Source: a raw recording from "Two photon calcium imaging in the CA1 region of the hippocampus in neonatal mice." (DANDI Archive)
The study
The authors image CA1 in unanaesthetised, head-fixed mouse pups 5 to 12 days old, usually recording spontaneous movements too, to ask how activity of pyramidal cells and inhibitory interneurons relates to the pup's movements and whether this changes with age.

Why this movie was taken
It is one of many spontaneous-activity recordings, not chosen for what it shows, and may be uneventful. Pup 171029_171110, postnatal day 12, genotype listed as 'GadCreGCaMP leak'; the record does not explain which cells express the sensor. The plane is the CA1 pyramidal cell layer. One grey panel shows GCaMP6s, brighter when calcium rises in active neurons; no marker separates cell types. The clip is a 59.75 s excerpt of 216 frames, about 0.28 s apart, each averaging 3 raw frames, so fast events are blurred. Displayed pixels are nominally 1 µm (about 338 by 352 µm); orientation may be rotated or mirrored. Motion was corrected by the authors, edges trimmed, smoothing light, contrast fixed, bleaching uncorrected. Body movements can still shift the focal plane. Long movements were recorded at 0.0-1.9, 7.9-33.4 and 45.2-59.8 s; no stimulus is mentioned.

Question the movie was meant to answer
Which cells, if any, change in fluorescence, when and where, and does this bear any relation to the recorded movements?

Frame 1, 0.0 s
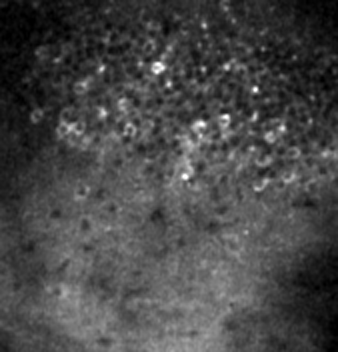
CA1 pyramidal cells pack into a thin sheet of somata, with their dendrites and axons running in the neuropil on either side and sparser GABAergic interneurons controlling them. The imaging plane probably cuts this curved sheet at an angle: tightly packed small cell bodies fill one half, while the other is diffuse neuropil, stratum oriens or radiatum, with only scattered dark profiles that could be unlabelled somata or vessels.

When a neuron fires, calcium enters through voltage-gated channels, binds GCaMP6s and brightens the cell for a second or more. In newborn rodents, twitches and startles often send sensory feedback that drives hippocampal bursts, relayed by the entorhinal cortex (PMC10217913). In the second week synaptic inhibition is already effective, yet CA1 is at its most bursty, around P11 (PMC9762703). At P12 this pup is in that bursting period, and the recording asks whether its firing still follows movement.

The pup is in a recorded movement now. A few dozen cells stand out as rings or crescents, because the sensor fills cytoplasm but is largely excluded from the nucleus; most neighbours are dark, weakly outlined discs. One frame cannot separate active cells from those that simply express more sensor, and a few compact, filled spots may be dendrites, grazed somata or overloaded cells. Neither brightness nor shape identifies interneurons here.

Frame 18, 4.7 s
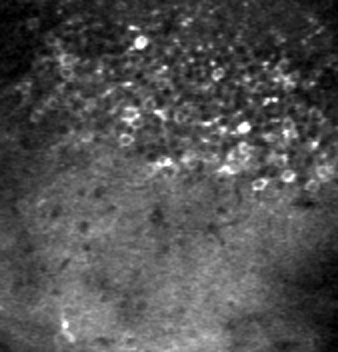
CA1 neurons fire in small, shifting groups, then many light up together while no long movement is recorded. During the first movement, one soma near the layer's edge flares at 0.8 s and fades to a faint ring by 2.2 s, as expected of GCaMP6s after a brief burst of spikes. The layer is quieter just after movement ends. Another edge cell brightens by 3.1 s. Between 4.2 and 4.7 s the brightened area of the layer grows about fourfold, with dozens of scattered somata bright, along with a short forked process deep in the neuropil, probably a dendrite.

Most cells bright at 0.0 s have since dimmed, so much of that brightness was probably activity, not fixed expression. The neuropil also brightens by about a fifth over the same half second, even far from the layer, as expected if many axons and dendrites fired together. Its main dark profiles stay in place, but its finer structure changes abruptly at 4.4-4.7 s, so a small jolt of the tissue may coincide and reveal some cells.

The 4.7 s event comes about 3 s after movement stopped. It may be an internally generated burst or a response to a twitch too short to be listed as a long movement; the jolt leaves the twitch a real possibility.

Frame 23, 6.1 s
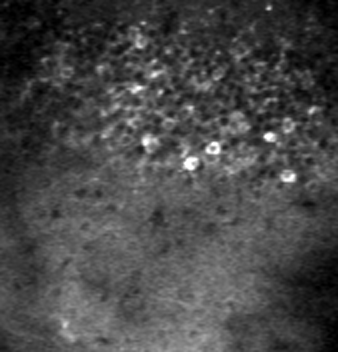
The population burst peaks at about 5.0-5.3 s and then subsides, still with no long movement recorded. CA1 cells join over more than a second rather than in one volley: a ring-shaped soma near the layer's edge and another farther along flare at 5.3 s, a neighbour follows at 5.6 s, and one more brightens at 5.8-6.1 s. Most early participants are dim by 6.1 s, probably because their spiking stopped and calcium was pumped out, leaving a handful of late cells bright. One edge soma, bright at 4.7 s, fades and then brightens again by 6.1 s, suggesting renewed firing.

Staggered recruitment probably reflects input that keeps arriving from CA3 and the entorhinal cortex, the main excitatory inputs to CA1 at this age (PMC9762703), because functional links between CA1 pyramidal cells are weak (PMC13753995). Inhibition may help end the burst, but interneurons cannot be identified here. The deep process fades too. Some of the neuropil's small dark profiles change in contrast, so a slight focal shift may contribute, although it would not readily explain individual cells rising while neighbours fall.

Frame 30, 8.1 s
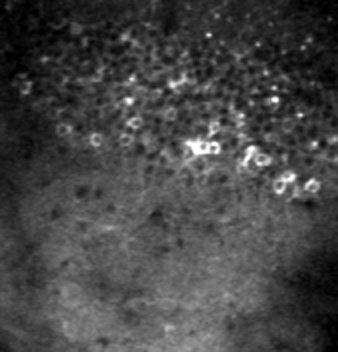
CA1 starts a second round of firing before the next recorded movement begins at 7.9 s. The late cells of the previous burst fade through 6.7 s, but by then another soma near the layer's edge has flared. A neighbour follows by 7.2 s, and more edge somata join by 7.5-7.8 s, along with an elongated structure that is probably a proximal dendrite. Feedback from this long movement cannot have started these responses; spontaneous network drive or an unlisted twitch could have.

Between 7.8 and 8.1 s, a compact group of adjoining somata brightens abruptly. One ring lies where a bright cell had faded, suggesting renewed firing. This coincides with movement onset, so early sensory feedback or shared motor-related input is possible, but one coincidence cannot show cause.

The focal plane probably also shifts slightly: nuclei sharpen, fine puncta emerge and a neuropil profile changes shape. Some apparent recruitment, including the clustered flare, may therefore be newly exposed cells.

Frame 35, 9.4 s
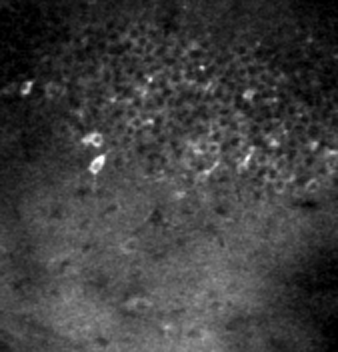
The cells that flared around movement onset now quiet down, even though the movement continues. The compact cluster fades over about a second, but its rings can still be traced at 9.4 s, so falling calcium after a brief burst probably accounts for much of the dimming. Somata farther along the layer's edge fade as well.

A large, pear-shaped neuron just outside the packed layer goes from a faint outline at 8.6 s to bright at 8.9 s, with processes leaving both ends. Its size, position and shape would suit an interneuron, but a displaced pyramidal cell is possible. Faint rings also emerge in the neuropil and an oblique process appears, so movement has probably shifted the focal plane, and part of this cell's rise may be exposure rather than firing.

From 8.9 to 9.4 s the view is steadier. A neighbouring pair brightens while the pear-shaped cell stays in place, and one soma within the layer rises gradually: better candidates for firing during movement.

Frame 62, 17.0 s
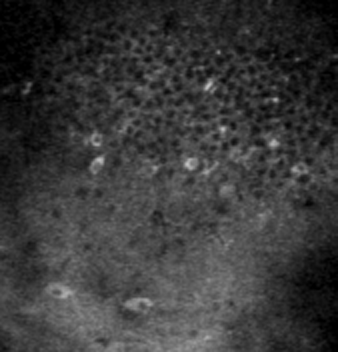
CA1 keeps firing during the movement, but in small groups that turn over rather than one sustained population response, with less than half the bright layer area seen just before onset. Edge somata brighten by 10.6 s and others join by 12.0 s, including one that stays bright at 13.3 s. The layer is quieter at 14.5 s, then a sparse burst appears at 15.6 s: a ring-shaped soma and an intensely bright neighbour flare, and the 12.0 s edge cell brightens again. By 17.0 s the ring is lost and the other two have dimmed, consistent with brief spiking followed by calcium clearance. Continuous movement therefore does not hold these cells active, though individual twitches within it could trigger bursts.

The soma that rose gradually inside the layer stays visible throughout, suggesting repeated firing or high expression. The pear-shaped cell dims, is nearly lost at 14.5 s and returns. Two large cells in the neuropil, probably interneurons by position, become clear, one by 12.0 s and the other by 14.5 s, and persist. Because dark neuropil profiles also change, a focal shift may explain much of these slower changes.

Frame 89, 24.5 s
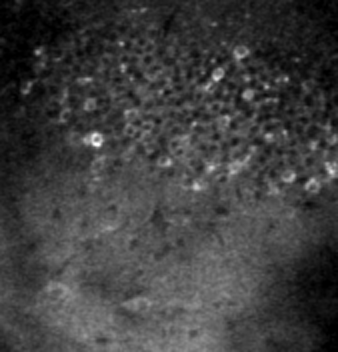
CA1 goes from local flares to wider recruitment while the pup's recorded movement continues. At 19.5 s, a tight group of somata near one end of the layer's edge becomes intensely bright, then dims to rings by 20.6 s as different edge cells light up at the other end. In the neuropil near the pear-shaped cell, a lone neuron flares abruptly at 21.7 s and decays over about a second and a half, the clearest single-cell transient here. By 22.0 s small bright puncta dot the layer, probably dendrites cut across, belonging to active cells whose somata lie out of plane.

At 23.3 s a patch of adjoining somata flares, and recruitment peaks at 23.6-24.2 s, when rings also stand out deeper in the layer; by 24.5 s these are dimming. The ring-shaped soma beside the pear-shaped cell brightens at 20.6 s, dims, and is bright again by 24.5 s, suggesting repeated firing. Successive twitches, or bouts of input from CA3 or the entorhinal cortex, could drive such turnover.

The pear-shaped cell peaks at 18.3 s, and both large neuropil cells brighten at 19.5 s, then blur by 24.5 s. A focal shift probably contributes to that loss and may expose some late rings.

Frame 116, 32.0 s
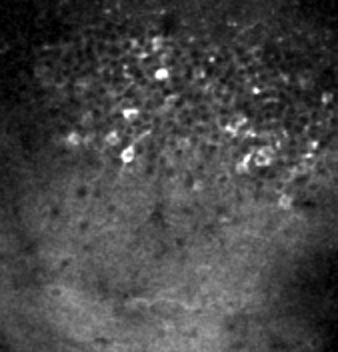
CA1 falls nearly quiet, then builds a strong burst, all within one recorded movement, so firing does not simply track whether the pup is moving. Most rings dim by 25.6 s, a different sparse set appears at 27.0 s, and few cells remain bright at 28.3 s. Adjoining edge somata then flare at 29.5 s, recruitment spreads along the layer by 30.6 s, and by 32.0 s several cells are intensely bright. A vigorous twitch, or rising input from CA3 or the entorhinal cortex, could drive this build-up.

One edge neuron brightens at 29.5 s, dims, then flares at 32.0 s, suggesting renewed spiking. Its thick process now shows, running into the layer. If this is a pyramidal apical dendrite, the broad neuropil is probably stratum oriens.

Both large neuropil cells sharpen at 25.6 s as another appears nearby, then fade along with the pear-shaped cell. This favours focal shifts for these cells, and some of the burst may also be newly exposed somata.

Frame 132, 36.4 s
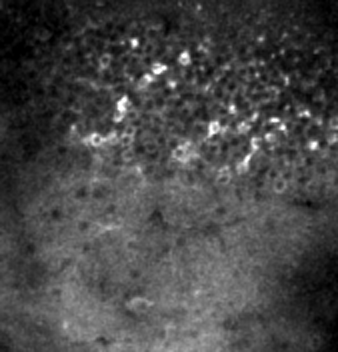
CA1 firing outlasts the movement, subsides, then recruits a new population about 3 s after movement ends at 33.4 s. During the movement's last second the burst passes to other cells: the edge neuron with the thick process dims to a ring by 32.8 s, while a neighbour along the edge flares, and more somata join by 33.3 s. After movement stops, a few cells inside the layer flare at 34.2 s and fade within about a second. An adjoining soma follows at 35.0 s, and CA1 is comparatively quiet by 35.6 s.

By 36.4 s scattered somata flare along the edge and deep in the layer. An elongated edge structure bright at 32.0 s is bright again, consistent with renewed firing. A thin neuropil process and a large outlined profile stay visible from 35.0 s, so a focal shift is a weaker explanation here.

The 4.7 s burst had a similar delay. Release from movement-linked inhibition is possible, as are unlisted twitches or chance; two cases cannot decide.

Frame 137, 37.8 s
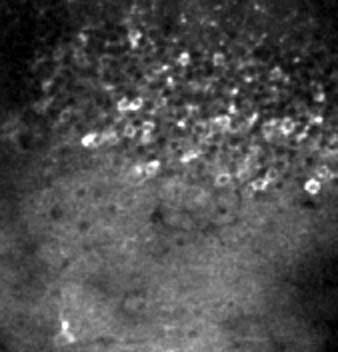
The burst after movement keeps going by passing between CA1 cells, with no long movement recorded, and widens again to peak at 37.8 s. Several somata bright at 36.4 s dim over the next second, as calcium clearance would predict. Meanwhile a tight group at the layer's edge flares at 36.7-37.0 s, and a nearby band of adjoining somata lights up at 37.0 s. At one end of the edge, a neighbour of the earlier bright ring flares at 37.2 s; at the other, a soma goes from faint ring to intense between 37.2 and 37.5 s, with more joining beside it by 37.8 s. Shared input from CA3 or the entorhinal cortex, arriving over time, could produce this stagger.

Deep in the neuropil, the short forked process that lit up in the 4.7 s burst flares again at 37.5 s, in the same place and shape. It therefore takes part in both broad bursts seen so far, and may be a dendrite or part of an interneuron.

From 37.2 s the evidence for firing weakens: the thin neuropil process fades, the large outlined profile changes shape and curved outlines emerge, so a focal shift probably exposes some late cells and may help reveal the forked process. The flares at 36.7-37.0 s are safer.

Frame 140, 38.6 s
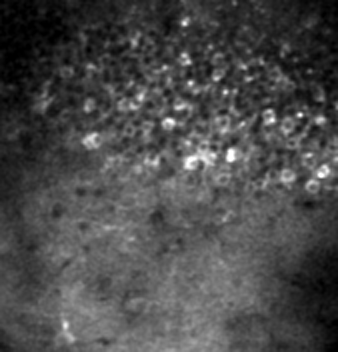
CA1 keeps the post-movement burst going by recruiting fresh cells as earlier ones decay, about 5 s after the last long movement ended. The intense soma at one end of the layer's edge dims gradually from 37.8 s, while its neighbour brightens at 38.4-38.6 s; a bright pair inside the layer also fades, consistent with calcium clearance after brief spiking. The forked process deep in the neuropil dims only partly.

Between 37.8 and 38.4 s, new rings appear across the layer while the large outlined profile in the neuropil sharpens, then blurs again by 38.6 s, so the focal plane probably wavers slightly and may expose some of them. From 38.4 to 38.6 s many rings hold their shape, making the next step better evidence for firing: a soma near the edge, already bright, is joined by adjoining cells, and a compact bright spot flares nearby, where only a faint ring was visible. Another soma farther inside the layer also brightens. Such tight clustering could reflect shared input or local excitation, though an unlisted twitch remains possible.

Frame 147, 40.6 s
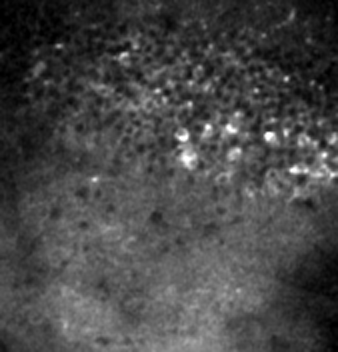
CA1 passes the burst on to new neurons 5-7 s after the long movement ended, so ongoing movement is not needed to sustain it. At 38.9 s a faint ring at the layer's edge becomes intense while a soma farther inside flares. Nearby rings and the neuropil's large outlined profile largely hold their form, making firing the likelier cause. Recruitment then widens into a second peak at 39.5 s, nearly as broad as the one at 37.8 s, before subsiding. The edge ring stays bright until 39.5 s, then fades over about a second, as calcium clearance would predict, while the intense neighbouring soma declines more slowly, perhaps after more spikes.

Somata inside the layer join by 40.3 s, and another ring and an elongated edge structure brighten at 40.6 s. From 39.5 s, however, the focal plane probably shifts: many rings vanish at the layer's quieter end and new dark neuropil profiles appear, so some late recruits may be newly exposed.

The deep forked process recovers slightly with the 39.5 s peak and then fades within about a second as the burst subsides, so it follows the population, although the focal shift may hasten its loss.

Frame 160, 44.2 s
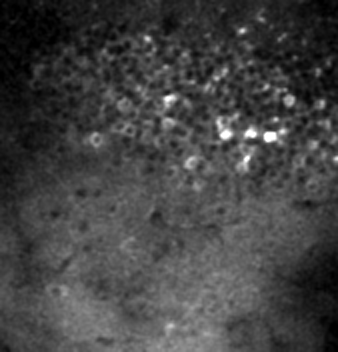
CA1's long burst wanes, but a few cells become intense one to two seconds before the next recorded movement at 45.2 s, so feedback from that movement cannot have started their firing. Most cells bright at 40.6 s dim by 41.1 s, when a chain of somata and processes lights up from inside the layer to its edge. At 41.4 s a ring-shaped soma at the quieter end flares, then fades over the next couple of seconds, the fast rise and slow decay expected of GCaMP6s. Rings and neuropil outlines also change until about 43.1 s, so focal shifts probably contribute here.

As the layer as a whole keeps dimming, one soma becomes intense at 43.1 s and a distant one at 43.4 s. By 44.2 s the first is fading, while the other stays bright and two near neighbours have joined it, suggesting shared input or local excitation. That persistent cell lies where one was bright at 40.6 s, so it has probably fired again. Neuropil profiles hold steady from 43.1 s, favouring firing. This is a local flare within a declining population, not a new broad burst. As before 7.9 s, it could be spontaneous, motor-related or driven by an unlisted twitch.

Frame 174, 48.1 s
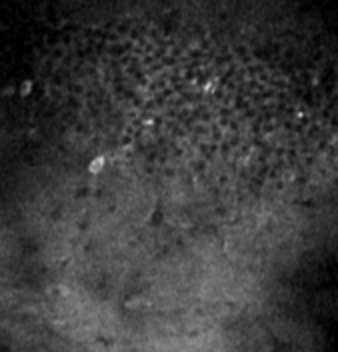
A few more CA1 cells join before the pup moves, then the whole layer gives way to near quiet once the long movement is under way. At 44.7 s, half a second before movement onset, a ring-shaped soma farther along the layer becomes intense and a compact neighbour flares. Most of these cells are fading by 45.6 s; the brightest of the clustered trio declines more gradually through 47.5 s, as slow calcium clearance would predict. One edge soma brightens modestly at 45.6 s, and a few small spots and an elongated structure, probably a dendrite, at 46.1-47.5 s. Movement onset therefore brings no broad new response here. Instead the brightened area of the layer shrinks roughly tenfold between 45.0 and 48.1 s, and the deep neuropil dims by about a tenth, as it would if much of CA1 stopped firing together.

The pear-shaped neuron is invisible at 44.7 s, outlined by 46.1 s and bright by 46.4-47.5 s, repeating its appearance about a second after the 7.9 s onset. Two more cells emerge at the layer's far end by 46.7 s as neuropil profiles change, so movement probably brings a deeper or shallower plane into focus. That could also hide active somata, making the quiet partly apparent, although movement-linked firing of the pear-shaped cell remains possible.

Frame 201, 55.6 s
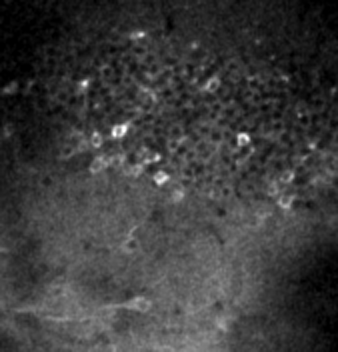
CA1 leaves its quiet spell only in sparse, scattered flares during this movement; no broad burst follows movement onset. An elongated soma beside the pear-shaped neuron flares at 48.4-48.6 s and decays over about two seconds. Adjoining somata at the layer's far end brighten from 49.7 s, are bright until 50.6 s, then fade. Two nearby somata in the layer become intense together at 52.0-52.2 s; one dims by 53.9 s while the other persists to 55.6 s as a ring, perhaps after more spikes. A chain along the edge joins at 54.5 s, and another soma flares at 55.3-55.6 s. The bright area of the layer nevertheless stays below 2%, a small fraction of that in the bursts between movements. Individual twitches or passing input from CA3 or the entorhinal cortex could drive these flares.

One large neuropil cell shows a long process roughly parallel to the layer by 55.6 s, which would suit a horizontal stratum oriens interneuron. It fades while the other large cell sharpens at 51.7-53.1 s, then returns, so focal shifts probably reveal these cells and some edge recruits.

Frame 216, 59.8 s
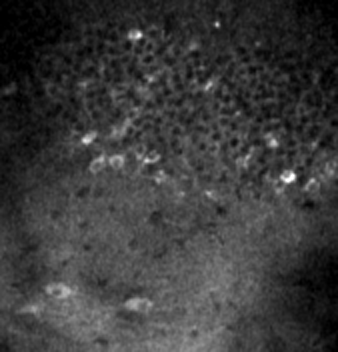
CA1 recruits a few more cells and then lets its activity ebb, while the pup is still in the recorded movement. Most somata bright at 55.6 s dim by 56.1 s, when a compact cell inside the layer, first bright at 55.0 s, and another deeper along it become intense. A ring at the edge and a second inside the layer join by 57.0 s. The first compact cell then declines through 58.9 s, fitting slow calcium clearance. Activity reappears at the layer's far end from 58.4 s, where one soma is intense by 59.8 s as a cell at the opposite end flares.

The large neuropil cell loses its long process by 56.1 s, so the plane probably shifted then. Both large cells stay visible afterwards without following the layer's turnover, making firing likelier for the later flares, although some layer outlines still change.

Over this minute, no burst reliably follows movement onset. If anything the relation is inverse: well into the two long movements the layer shows three to four times less bright area than between them, though firing had already built up in the last four seconds of the second movement. Untracked twitches, focal shifts and the small number of movements prevent a firm link.

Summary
CA1 pyramidal cells fire in brief, staggered groups rather than in a single volley. Spikes admit calcium, GCaMP6s brightens quickly, and clearance dims each cell over about a second or more. Bursts travel through changing sets of somata, probably under shared input from CA3 and the entorhinal cortex, the main excitatory drive to CA1 at this age (PMC9762703), with inhibition perhaps limiting them.

The broadest burst peaked at 5.0-5.3 s without a recorded long movement, and another round began just before movement at 7.9 s. During that movement firing became sparse, with small groups turning over and near silence at 14.5-17 s, a modest rise at 23.9 s, then a strong build-up from 29.5 s. Firing outlasted the movement's end at 33.4 s and peaked again at 37.8 and 39.5 s. It was waning, with only a local cluster flaring from 43.1 s, when movement resumed at 45.2 s, and it fell to near quiet by 47.5-49.5 s. Only scattered flares followed. Focal shifts repeatedly hid or exposed cells, so some recruitment is uncertain.

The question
Partly answered. Scattered and clustered somata throughout the packed layer change, often near its edge, while a pear-shaped cell and large neuropil cells change more slowly. Rises at 36.7-37.0, 38.9 and 43.1-43.9 s, when neighbouring structures largely held steady, are the firmest evidence of firing.

Long movement is not needed for bursts, and none reliably follows onset. The relation looks inverse: at 10-29 s and after 47 s, within movements, the bright area of the layer is three to four times smaller than between movements, new brightenings are rarer and deep neuropil is about a tenth dimmer. Firing falls within 2-3 s of both onsets. However, the first movement (0-1.9 s) and the end of the second (29.5-33.4 s) were active, movement also changes the focal plane, and three movements could show this by chance. Two other P12 pups, whose movements lasted about 1-5 s, showed no overall difference. Short twitches are unlisted and cell types cannot be separated.

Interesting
1. Adjoining somata often flare together (19.5, 36.7-37.0, 38.6 s), perhaps through shared input or common lineage. Confidence is low to moderate, because light spills between packed cells, and another study at this age found that bursts recruit CA1 cells almost at random (PMC9762703). Test: compare pairwise correlation with distance after neuropil and motion correction, then use paired patch recordings.

2. Broad bursts appear about 3 s after two movements end (4.7, 36.4 s), and the same deep forked process lights up only in these two. This could reflect release from movement-linked inhibition or a change of brain state. Confidence is low: there are two cases, firing had already risen before the second movement ended, and the tissue may have jolted at 4.4-4.7 s. Test: align many movement offsets against shuffled times, with field-potential and muscle recordings, then silence interneurons.

3. The pear-shaped cell emerges about a second after onset twice (8.9, 46.1-46.7 s), just as the pyramidal layer quiets, and could be a movement-linked interneuron. Confidence is low: cells and outlines look alike at 9.4 and 59.8 s, suggesting movement brings back a similar depth. Test: image several planes with a static second marker and an interneuron label.

